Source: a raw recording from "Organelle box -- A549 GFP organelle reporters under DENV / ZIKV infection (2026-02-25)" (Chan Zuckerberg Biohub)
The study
Live A549 human lung adenocarcinoma cells, each well carrying one GFP-tagged organelle marker (EDC4, MAP1LC3B, NCLN, ATP1B3 or GOLGA2), were imaged in 3D every 6 h on a spinning-disk confocal, in two uninfected wells, a Dengue-infected well and a Zika-infected well per marker. The collection allows organelle markers and cell appearance to be compared across these conditions over time.

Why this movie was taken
It is one of 9 fields from the Dengue well (C4) of the ATP1B3 line; fields of one well may overlap and are not independent replicates. Left: GFP-tagged ATP1B3, a plasma membrane marker, as a maximum projection that may not span the whole cell depth (gamma 0.7, fixed contrast; the brightest parts can saturate). Right: label-free phase, one plane, reconstructed from brightfield. There are 4 frames, at 0, 6, 12 and 18 h after the first; 0.352 µm per pixel. Filming began a few hours after virus was added; the exact delay and dose are not given. No channel reports which cells are infected. Cells can move, divide or detach unseen between frames. Bleaching, drift and focus are uncorrected. The field was not chosen for what it shows and may be uneventful.

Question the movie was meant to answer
Do the distribution and brightness of ATP1B3-GFP, and the shape, number or condition of the cells, change over 18 h in the Dengue-infected well, and would any change differ from that in uninfected or Zika wells?

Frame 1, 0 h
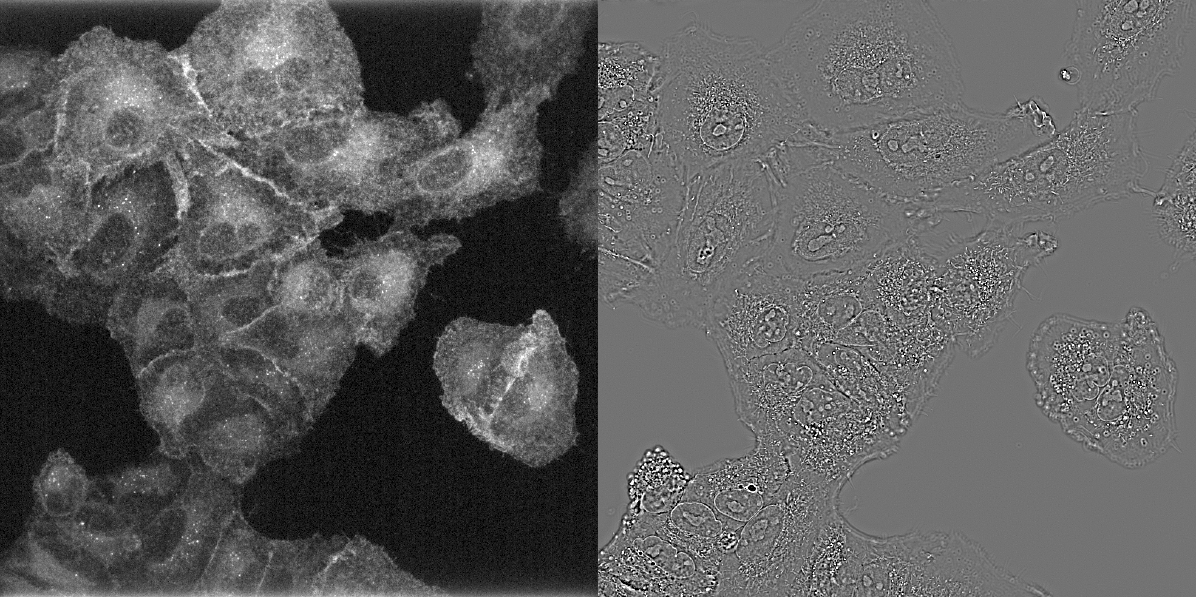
These A549 lung epithelial cells carry GFP on ATP1B3, the β3 subunit of the Na,K-ATPase. In other work, β subunits pair with the catalytic α subunit in the ER and escort it through the Golgi to the surface, where the pump exports three Na⁺ and imports two K⁺ per ATP. Dengue enters by endocytosis and replicates on remodelled ER membranes, so infection could plausibly alter the marker's synthesis, trafficking or surface retention, or eventually cell survival.

At this first time point the cells form spread, cohesive islands with open substrate between them. ATP1B3 covers their surfaces and is strongest along many cell-cell borders, including the seam of an isolated pair, where two membranes lie together, sometimes steeply or overlapping, and add up in projection. An internal pool is also present: haze and puncta beside nuclei, probably Golgi and endosomes, and a rim around some nuclei that suggests ER-resident protein still being made. Phase shows intact nuclei with nucleoli and granular cytoplasm; one compact, coarsely granular cell at an island's edge may be stressed, but its cause is unknown. There is no widespread rounding or loss. Hours after virus addition this fits early infection or none, since neither channel identifies infected cells.

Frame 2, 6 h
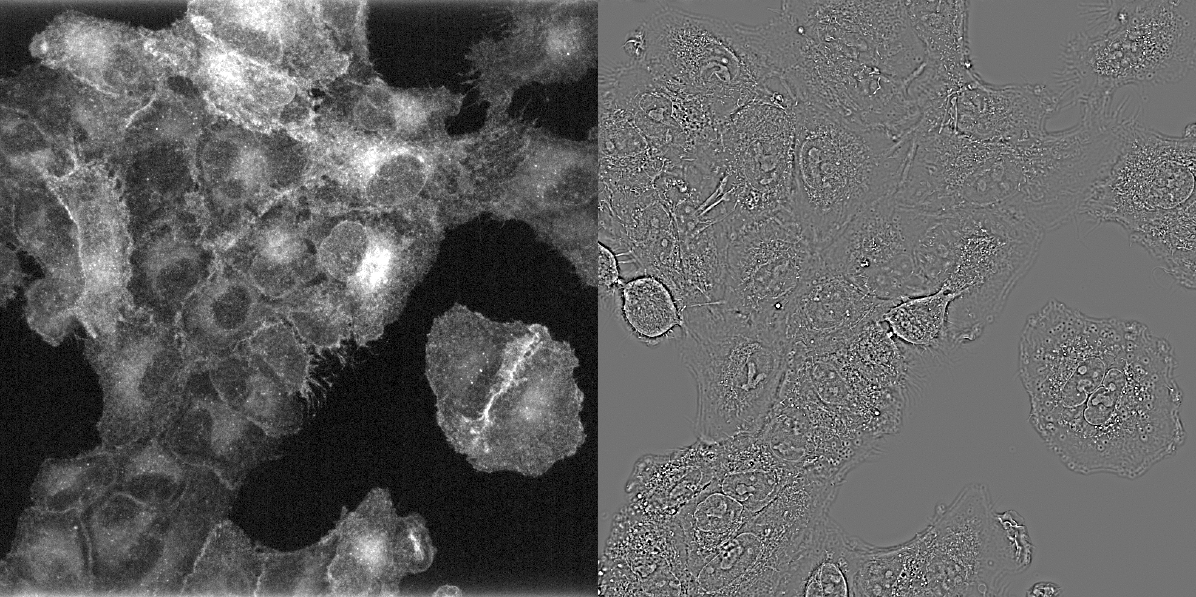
The island reorganised over these six hours while staying cohesive: cells crawled and changed neighbours, closing a small gap (about 200 µm²) in its interior, and most cannot be matched one to one across so long an interval. The isolated pair can be followed. It has spread over nearly a quarter more area and kept its contact, where ATP1B3 now forms a stronger, more continuous seam, probably from more membrane stacked or overlapping there.

Fine ATP1B3-coated fibres fringe some free edges, probably retraction fibres or filopodia left or extended by moving cells. Surface signal persists, but brightness differs more between cells. Several cells now hold ATP1B3 in a patch beside the nucleus, one of them intense and lying over granular, organelle-rich cytoplasm. Pump subunits may be concentrating in the ER, Golgi or recycling endosomes, or thicker cytoplasm may simply add up in projection.

Phase shows compact, high-contrast cells. One at the free margin has tapered processes, which suggests retraction or weakened adhesion; a smoother, rounder one lies beside another at the field's edge and could be dividing. The compact granular cell seen at 0 h is no longer distinct, and a spread cell occupies its place, so it had probably not been dying. Most cells remain spread, so there is no general cytopathic effect.

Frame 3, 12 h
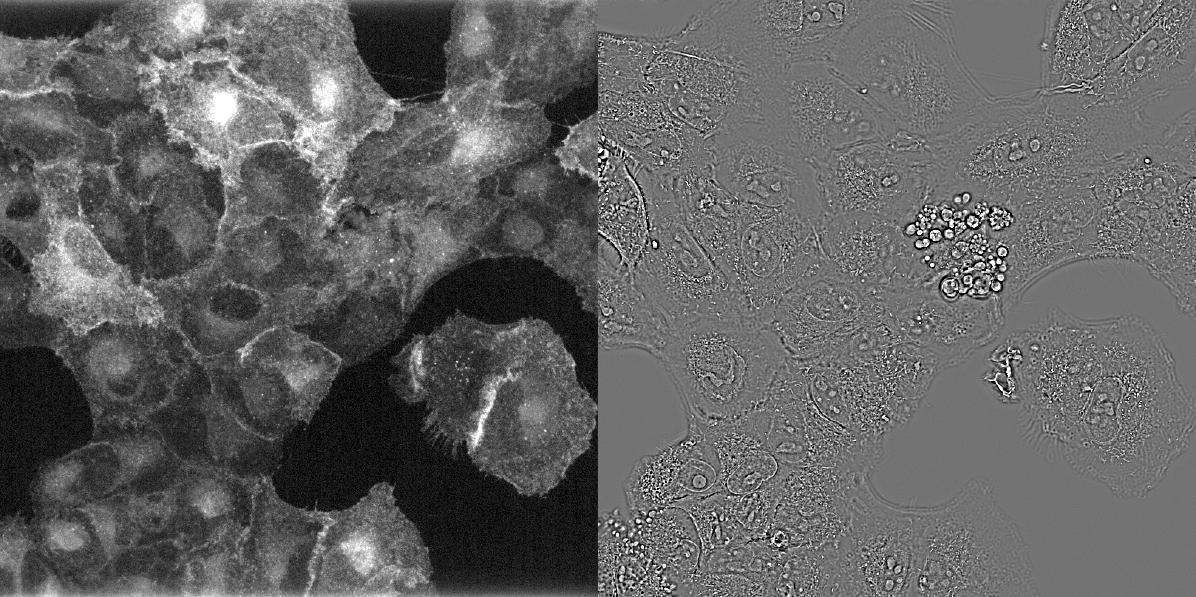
Many cells have now gathered ATP1B3 into a compact patch beside the nucleus: about ten show one, against about four at 6 h. In a clear case the patch is roughly 15 µm across, coincides with a granular organelle-rich zone and sits in the hollow of a crescent-shaped nucleus. Pump subunits may be held up in the ER or Golgi, or thick cytoplasm may add up in projection. In other work, flaviviruses, Dengue included, concentrate ER in perinuclear replication compartments (PMC10754076), so infection could produce this, but no viral signal is recorded. Border signal persists, arguing against general loss from the surface.

At least one cell near the island's free margin has probably died by apoptosis, leaving rounded, refractile bodies spread over about 35 µm. They lie over the place where the cell with the intense patch stood at 6 h and about 30 µm from the compact tapered cell, so either could be the source. They carry little ATP1B3, either because they lie above the projected depth or because they lost the protein. Coarse rounded bodies elsewhere lie among cells that were already granular, so a second death is less certain. Dengue can trigger apoptosis in other work, but uninfected cultures also shed dying cells.

The neighbours remain spread. The isolated pair keeps a shorter but still intense seam; fibres and a crumpled, ATP1B3-rich flap without a nucleus at one edge suggest that its lamella is retracting.

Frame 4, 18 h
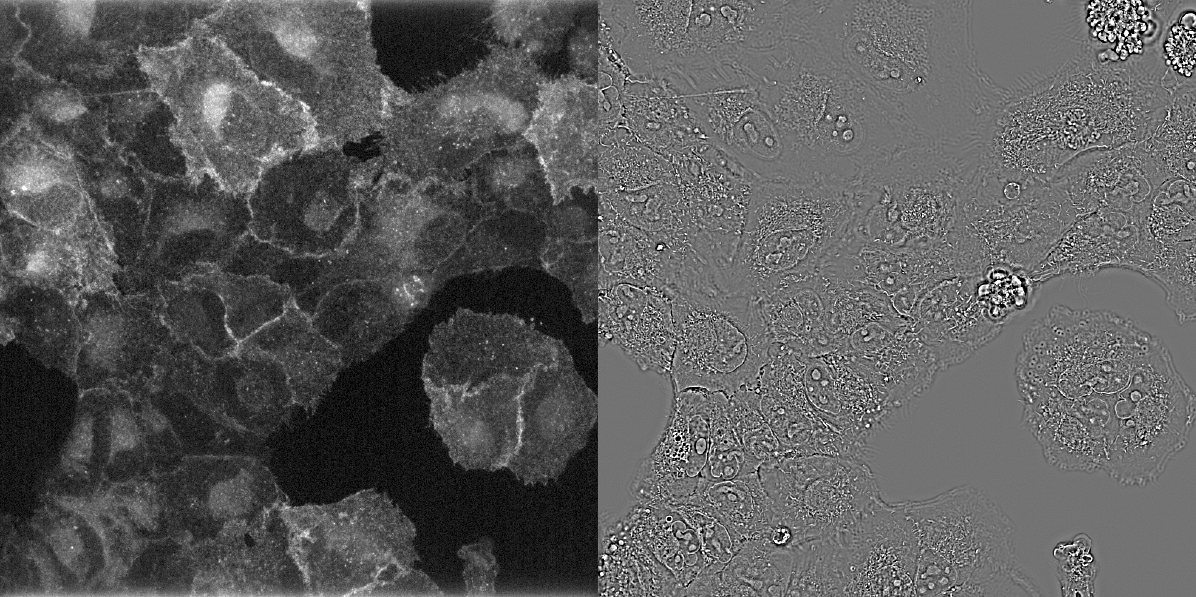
ATP1B3 has dimmed across whole cells, borders and interior alike: typical signal in cell-covered areas is about a fifth lower than at 12 h. Perinuclear patches are dimmer too and fewer stand out sharply, but at least six remain distinct from their own cytoplasm, some over a granular zone that pushes the nucleus aside. The pump subunit is therefore still concentrated there in these cells. Less synthesis or delivery to the surface could lower the rest, but bleaching or focus could contribute.

The dying cell's remains have been cleared, compacted or dispersed while the living epithelium stays cohesive. The broad cluster of bodies is gone and a compact one, about 17 µm across, sits at the island's margin. ATP1B3 marks bright puncta and curved membranes there, so pump-bearing membrane surrounds or clings to the debris; neighbours may be engulfing it, but shedding or a second death would also fit. Two other rounded, blebbed bodies have appeared elsewhere, where cells were spread at 12 h; they are probably further dead or dying cells, perhaps drifted in.

The isolated pair now appears to be three cells: three nuclei are visible, divided by branching, much weaker ATP1B3 seams. One cell may have divided, or another may have crawled in, since the group reaches the field's edge. Its fringe of fibres and crumpled flap are largely gone, so that edge has spread again.

Borders persist and a small gap has opened between cells. Local death with ongoing spreading does not by itself establish a Dengue effect.

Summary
ATP1B3 is the β subunit of the Na,K-ATPase; in other work it escorts the pump through the ER and Golgi to the surface. At 0 h the A549 cells form cohesive islands, with ATP1B3 over their surfaces, strongest at many contacts, and in diffuse internal pools. By 6 h cells have crawled and exchanged neighbours, closing an interior gap, some are compact, and about four hold ATP1B3 in a patch beside the nucleus. By 12 h about ten cells have such a compact patch, in one clear case nested in a crescent-shaped nucleus, and at least one cell near the free margin has probably died, leaving refractile bodies. By 18 h ATP1B3 is about a fifth dimmer across whole cells; at least six patches remain distinct. A compact cluster carrying ATP1B3 puncta occupies the margin, consistent with clearance or another death, and two more blebbed bodies have appeared. The isolated pair now appears to be three cells. Most cells stay spread and attached throughout.

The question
Yes, locally and partly in a way that differs from the uninfected wells. ATP1B3 gathers beside the nucleus: about ten cells at 12 h here and about seven in another field of this well, against none to two in each of three uninfected fields. A Zika field shows it more strongly, with very bright compact patches. The difference is smaller at 18 h, when uninfected fields have up to four. From 12 to 18 h typical ATP1B3 signal falls about 20% in both Dengue fields and 17% in the Zika field, against 5 to 11% in the uninfected fields, so bleaching alone is a weak explanation if illumination was equal. Cell cover stops growing in the infected fields but still rises in the uninfected ones. Border signal persists, so surface pump is not lost outright. Cell condition changes locally, with probable death at 12 and 18 h, but no widespread cytopathic effect; rounded, blebbed cells also occur without virus. Net cell number is unclear because cells enter, leave and overlap. Infected cells are unmarked, the wells are few and started at different density, so a Dengue cause is plausible but not shown.

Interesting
1. Compact juxtanuclear ATP1B3 patches over granular cytoplasm, sometimes indenting the nucleus (12–18 h). In other work Zika and Dengue concentrate ER in perinuclear replication compartments (PMC10754076), Dengue triggers ER stress in A549 cells (PMC2045667), and pump β subunits can be retained in the ER of stressed alveolar cells (PMC7073107). ER retention is therefore a good guess; Golgi or thick cytoplasm also fit, and uninfected cells have a few patches. The change is clear, its cause moderate to low confidence. Staining for dsRNA or NS3 with ER and Golgi markers in z-stacks, scored per infected cell, would test it.

2. ATP1B3 dims across whole cells between 12 and 18 h, more in the infected fields. Reduced synthesis or delivery is one explanation; focus and well differences remain. Confidence is moderate that it happened, low for cause. Surface biotinylation, total ATP1B3 blots and an infection reporter would separate these.

3. ATP1B3 puncta and curved membranes mark the marginal debris at 18 h, but little signal marked the larger cluster at 12 h, which lay over the place where the cell with the brightest perinuclear patch stood at 6 h. That cell or the nearby compact one may have died, and neighbours may be engulfing remains. Confidence is low. Imaging every few minutes with annexin V, a caspase reporter and a pH-sensitive dye, plus viral antigen staining, would test this.

4. Bright cells with ragged ATP1B3 edges appear to overlap dimmer neighbours (6–18 h). They occur in uninfected fields too, so they probably reflect uneven expression in the line or added height and membrane, not infection. Total Na,K-ATPase staining and a uniform membrane dye would separate these.

